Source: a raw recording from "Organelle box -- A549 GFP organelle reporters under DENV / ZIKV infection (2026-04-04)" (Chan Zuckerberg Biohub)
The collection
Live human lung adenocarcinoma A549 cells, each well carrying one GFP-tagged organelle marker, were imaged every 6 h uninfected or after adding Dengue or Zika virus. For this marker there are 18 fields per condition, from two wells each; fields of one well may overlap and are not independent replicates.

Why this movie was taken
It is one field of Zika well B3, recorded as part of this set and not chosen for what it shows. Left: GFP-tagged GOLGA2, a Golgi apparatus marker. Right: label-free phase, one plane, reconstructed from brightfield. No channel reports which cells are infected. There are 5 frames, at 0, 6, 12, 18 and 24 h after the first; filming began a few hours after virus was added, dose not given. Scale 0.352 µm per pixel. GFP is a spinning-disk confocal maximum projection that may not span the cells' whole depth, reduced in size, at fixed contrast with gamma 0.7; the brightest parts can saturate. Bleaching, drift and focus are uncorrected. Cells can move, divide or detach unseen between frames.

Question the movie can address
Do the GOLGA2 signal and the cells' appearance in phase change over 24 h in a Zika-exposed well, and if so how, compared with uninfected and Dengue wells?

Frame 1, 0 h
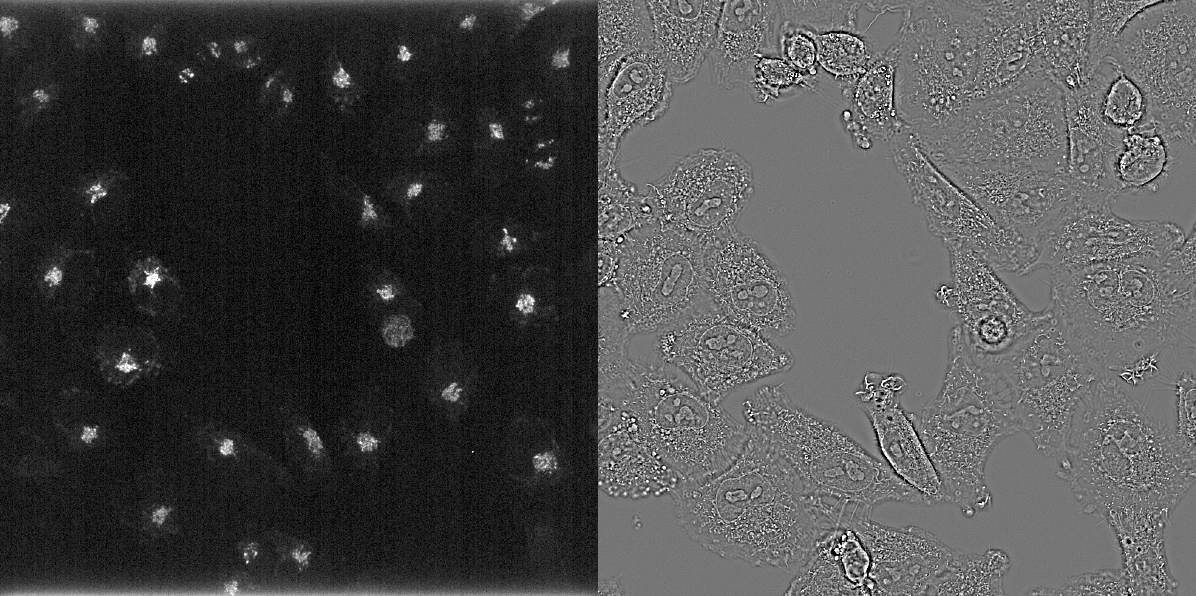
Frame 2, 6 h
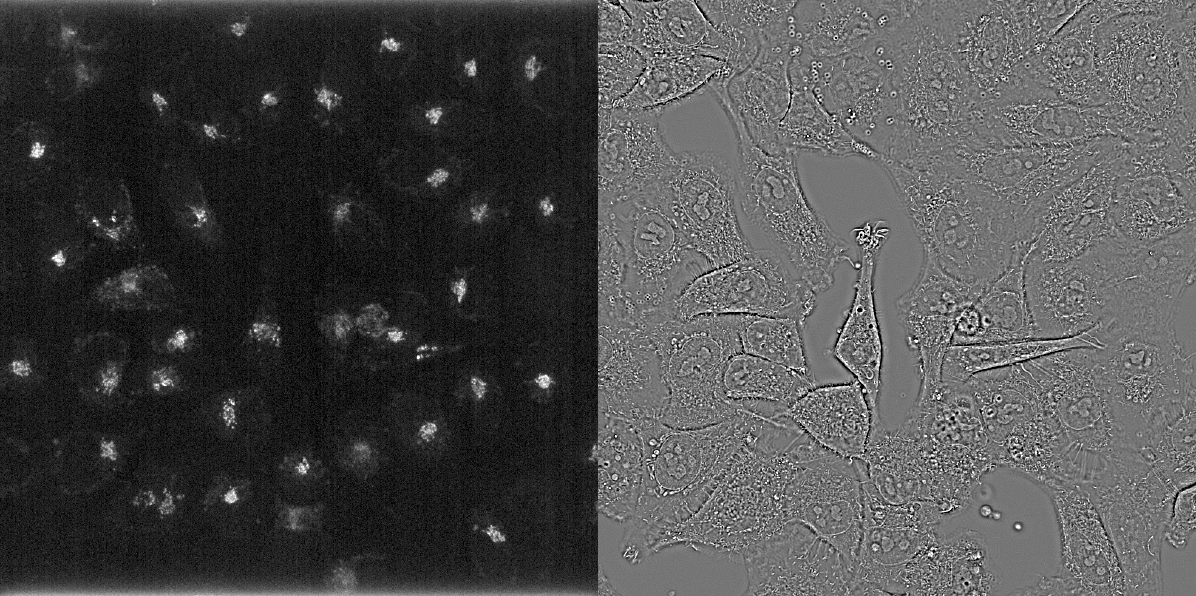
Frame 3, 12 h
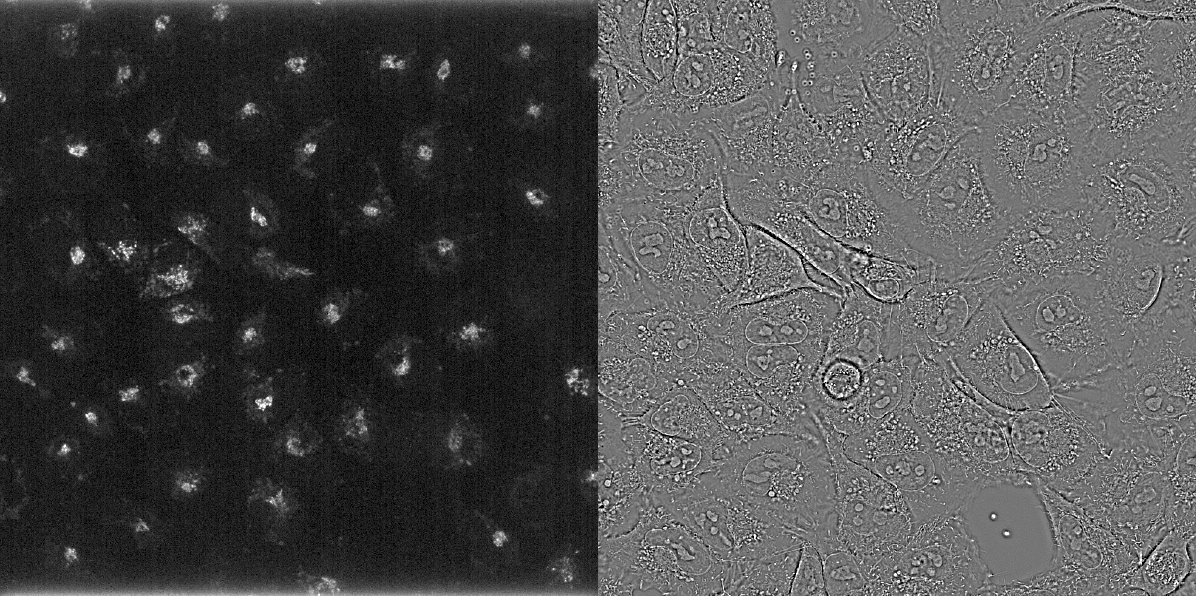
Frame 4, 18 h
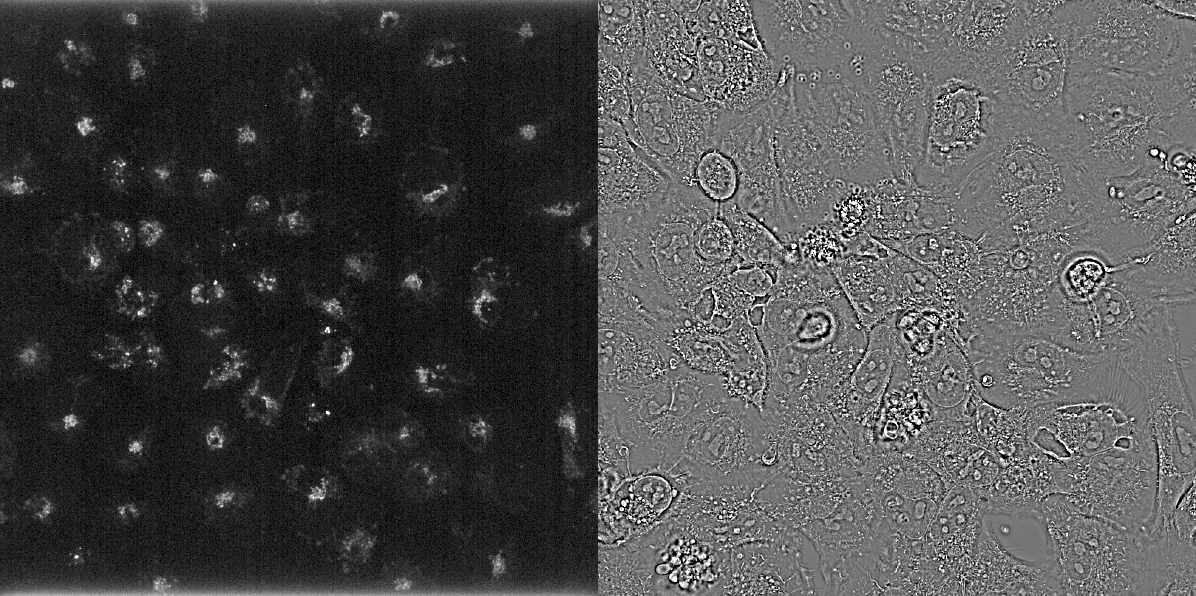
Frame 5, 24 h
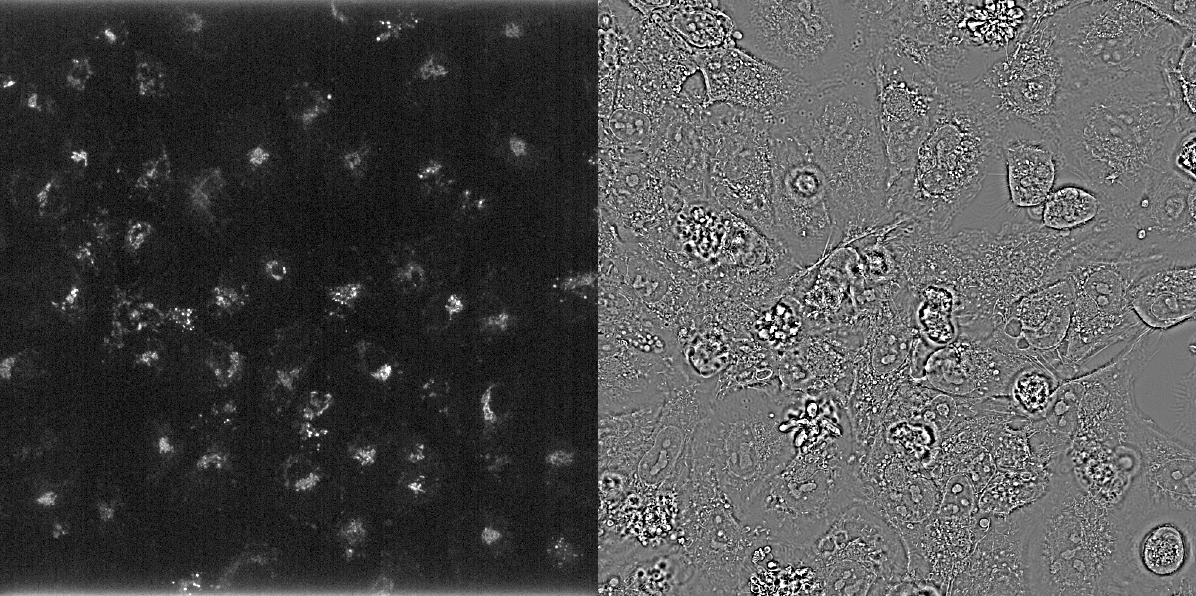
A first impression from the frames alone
Two kinds of Golgi breakup: swollen, separate GOLGA2 blobs in attached cells at 18 h, and small bright specks where cells have shrunk. Seen: at 18 h several central attached cells hold GOLGA2 as rounded, separate blobs around or across the nuclear area. GOLGA2 at shrunken granular bodies is instead a few very small bright points at 18 h, and tight groups of specks are common at 24 h. Known: caspases cleave golgins and tethers in apoptosis, and Zika can disperse GM130 in other cell lines. Inference: the blobs may be a pre-death or virus-driven stage (ribbon unlinking, swollen cisternae) and the specks a later death stage. They may also be two separate routes. If blobs come before caspase activation, the virus or cell stress would be acting on the Golgi directly.

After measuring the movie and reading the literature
Golgi breakup in virus-exposed cells still spread
In the four Zika- or Dengue-exposed fields examined, about a fifth to a third of Golgis in cells not yet looking shrunken were in separate pieces by 18–24 h of filming, against 2–4% in two uninfected fields; dying cells tended to hold smaller specks, but two distinct kinds of breakup were not shown.

Needed but impossible here: knowing which cells are infected, whether caspases are active, and whether clumps become specks in the same cell. The reader's mechanism is therefore untested.

A healthy A549 Golgi is one compact patch beside the nucleus. In this Zika-exposed field both reported looks exist. At 18 h five central Golgis are separate clumps; 3 of 5 lie in spread cells with visible nuclear detail, and 2 of 5 lie beside gaps or coarse granules and may be early dying. Shrunken granular bodies hold a few bright points at 18 h and tight speck groups at 24 h.

The result I keep is the breakup in phase-smooth areas. With each Golgi thresholded against its own peak, the share in three or more pieces at 18–24 h is 14/66 in the main movie, 14/58 in the same Zika well, 11/48 in the other Zika well and 23/71 in Dengue, against 3/79 and 2/97 in two uninfected fields. At 0–6 h all six fields are at 2–8%. The contrast holds in six threshold settings. It is not Zika-specific. It is not steady either: the second Zika well falls from 9/26 to 2/22. Fields and Golgis are not independent, and only one Dengue field was opened.

Two claims did not hold. Fragmented Golgis are not closer to granular bodies than intact ones in any of four exposed fields. And two distinct kinds are not established: in the main movie spot widths overlap and one class fits better than two, although specks in granular bodies are smaller when three other fields are pooled (0.80 v 1.14 µm). Specks are near the pixel limit and saturate, so projection and downsizing could shape this difference. Swelling cannot be seen. Similar fine points occur in dividing cells and at a granular body in an uninfected field.

A probable pair of neighbours goes from compact to clumped between 6 and 18 h with nuclei still visible; its fate at 24 h is ambiguous.

I infer virus-associated ribbon breakup before overt shrinkage, then generic condensation or fragmentation in death (55%). A single apoptotic programme with early and late looks is the main rival (35%).

No paper accompanies the record. GM130 dispersal by Dengue and Zika is published in Vero, BHK-21 and C6/36 cells, and by influenza in A549. What remains new is modest: the cell line, live 6 h timing, and breakup in cells not yet shrunken.

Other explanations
(a) One continuous death programme, with caspase cleavage of golgins giving blobs early and specks late: 0.35. FOR: overlapping sizes and one size class in the main movie; 18 h onset matches granular bodies; 2 of 5 blob cells look disturbed. AGAINST: 3 of 5 blob cells keep visible nuclear detail; fragmented Golgis are not nearer dying bodies (weak, as death need not be local).
(b) Mitosis: 0.03. FOR: scattered points in a dividing pair in uninfected2_0 at 12 h. AGAINST: blob cells are spread, and there is no late rise in uninfected fields. It explains some specks.
(c) Dimming, bleaching or focus: 0.03. FOR: median Golgi signal falls everywhere (main 69.8 to 40.7, uninfected_7 83.9 to 54.3), more in ZIKV_8 (81.2 to 33.1). AGAINST: relative thresholds keep the contrast in six settings. Focus differences between wells are not excluded.
(d) Crowding or overlap in projection: 0.04. AGAINST: uninfected2_0 has 48–50 Golgis and 2/97 fragmented late.

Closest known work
Nearest: PMC8648732 (opened): GM130 (=GOLGA2) becomes fuzzy, dispersed or expanded in Dengue- and Zika-infected Vero, BHK-21 and C6/36 cells fixed at 48 h; recombinant Dengue NS1 suffices in Vero and BHK-21. Same marker, both viruses, Golgi breakup; its Fig. 1 caption covers this. Different: cell lines, fixed endpoint, NS1 co-stain, no blob/speck staging in the passages read. Left as new: A549, live 6 h timing, and cells not yet shrunken.
PMC11627363 (opened at passages): avian influenza swells and fragments the Golgi in A549 by GM130, collapsing from about 24 h. Same cell line and marker, other virus.
PMC6616279 (opened at passages): review separating dispersed intact mini-stacks from shortened, swollen cisternae; names combined optical and electron microscopy analysis as critical. Not Zika.
PMC6992570 (abstract): HSV-1, GM130-linked Golgi stress and apoptosis.
PMC8435300 (abstract): Golgi barely visible by EM in Zika-infected glioblastoma cells.
Caspase cleavage of golgins is established knowledge; no primary paper on it was opened (searches 21, 30, 34).

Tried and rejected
Fixed-threshold counts: same direction but sensitive to dimming, replaced by relative thresholds. Two size classes: not supported in the main movie. Closeness to dying bodies: not supported in 4 of 4 fields. Blob-to-speck tracking: ambiguous across the 6 h gap and estimated layer shifts of up to about 35 pixels. Positive control: the spot measure picked up the visible fine points in uninfected2_0 at 12 h, median 0.67 µm. Projection: a maximum projection can overlay Golgis of stacked cells, hide depth and miss parts outside the stack; size reduction and saturation blur and broaden specks. This could produce or hide the blob/speck size difference, but is unlikely alone to make the exposed/uninfected contrast, since all fields were processed alike. No blinded scoring; 6 of 54 fields examined.

